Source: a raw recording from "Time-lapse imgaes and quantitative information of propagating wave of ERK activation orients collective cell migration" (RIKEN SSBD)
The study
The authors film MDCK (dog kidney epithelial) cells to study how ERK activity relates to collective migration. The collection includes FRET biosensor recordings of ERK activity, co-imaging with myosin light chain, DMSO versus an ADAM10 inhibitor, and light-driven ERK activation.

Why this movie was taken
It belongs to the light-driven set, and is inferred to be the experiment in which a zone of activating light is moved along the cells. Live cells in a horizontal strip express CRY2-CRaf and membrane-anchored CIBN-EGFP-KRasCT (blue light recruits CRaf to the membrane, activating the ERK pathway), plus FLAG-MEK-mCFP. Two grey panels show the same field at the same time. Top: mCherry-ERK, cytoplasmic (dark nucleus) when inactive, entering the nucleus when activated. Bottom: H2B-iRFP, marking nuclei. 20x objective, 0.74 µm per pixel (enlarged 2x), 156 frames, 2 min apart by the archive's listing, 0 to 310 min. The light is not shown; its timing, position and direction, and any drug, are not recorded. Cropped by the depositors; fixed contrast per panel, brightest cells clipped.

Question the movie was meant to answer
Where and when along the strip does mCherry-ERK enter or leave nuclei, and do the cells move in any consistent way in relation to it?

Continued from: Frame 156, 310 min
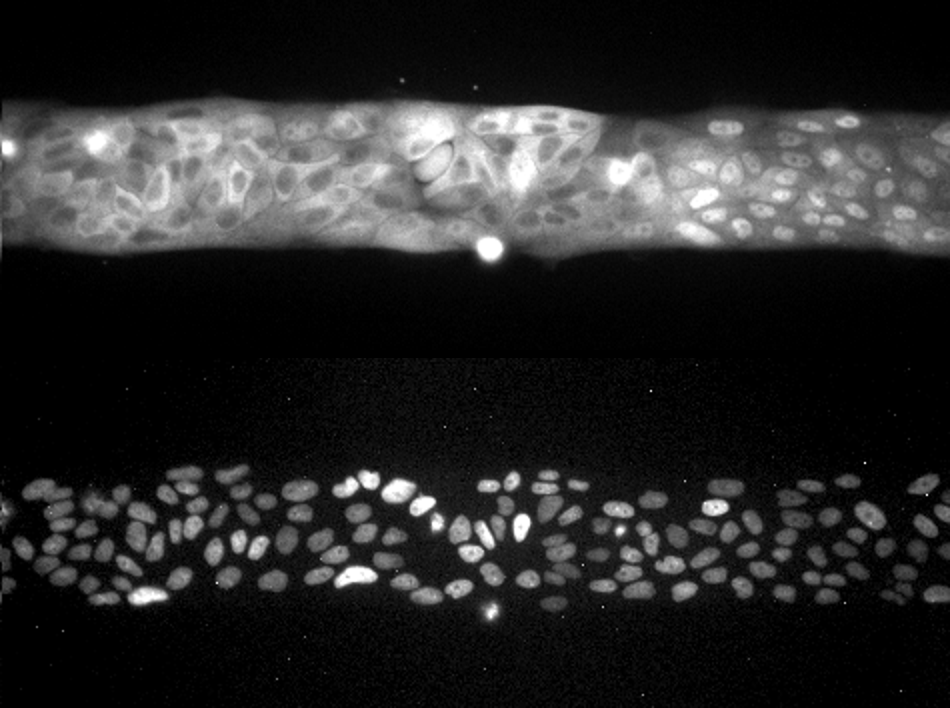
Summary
These MDCK cells form a confluent ribbon in which CRY2-CRaf can be recruited by light to drive MEK and ERK; nuclear mCherry-ERK reports activation. From 0 to 40 min ERK switched off almost together along the ribbon, then partly returned as a mosaic by 80–120 min, with only local movement. At about 126 min a block roughly 220 µm long, in the half opposite the first dividing cell, switched on nearly at once. From about 145 min it travelled toward that cell's end as a band 200–260 µm long. It advanced about 2.6 µm/min until 310 min, cells importing ERK at its front and losing nuclear ERK at its rear, so each stayed active for typically 70–85 min. CRaf recruitment followed by dephosphorylation probably explains this. Cells in the band moved against its advance, spreading apart at its front and closing up at its rear; many behind it stalled or partly reversed. Divisions continued throughout, and a few cells probably died.

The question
The movie shows clearly where and when mCherry-ERK moves after about 124 min: compare 132, 180, 256 and 310 min, when the block of bright nuclei occupies successive stretches of ribbon and dark nuclei return behind it. Movement is consistent for most, though not all, cells: one strongly H2B-labelled mid-ribbon nucleus shifts about 29 µm against the band between 180 and 256 min as it passes, then about 6 µm back by 310 min. A nucleus farther ahead shifts about 14 µm between 256 and 310 min. Nuclei moved fastest, near 0.5 µm/min, in the band's leading half, and slowed to almost nothing at its rear border. The simultaneous onset and steady pace point to imposed light rather than a spontaneous wave; in another ribbon of this collection without the light switch, ERK activity came and went in patches. Causation is answered only partly: the light is unseen, there is no unlit control of these cells, and some edge cells were already drifting the same way.

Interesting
1. Cells reverse only partly after the band passes, by roughly a fifth of their backward shift of about 20 µm, so one pass may leave net transport. The pattern is fairly sure here; its persistence is unknown because later-activated cells have little follow-up. Test with longer tracking, repeated passes and reversed light direction, with a MEK inhibitor as control.

2. Crowding behind the band accompanies a deepening mid-ribbon cleft, beside which a cell abruptly rounds with compact chromatin by 310 min. ERK-driven convergence could fold the epithelium or promote extrusion or death. The cleft is clear, the cause uncertain. Test with z-stacks, a junction marker and a caspase reporter, comparing moving with static light.

3. ERK falls nearly simultaneously along the ribbon before 40 min, then returns unevenly. A ribbon without the light switch shows a similar early fall, so handling may matter as much as setup light; tool expression could set the later patchiness. The fall is quite sure, the explanation a guess. Test with dark-kept and CRY2-lacking cells, logged light exposure and single-cell measurement of CRaf and CIBN levels.

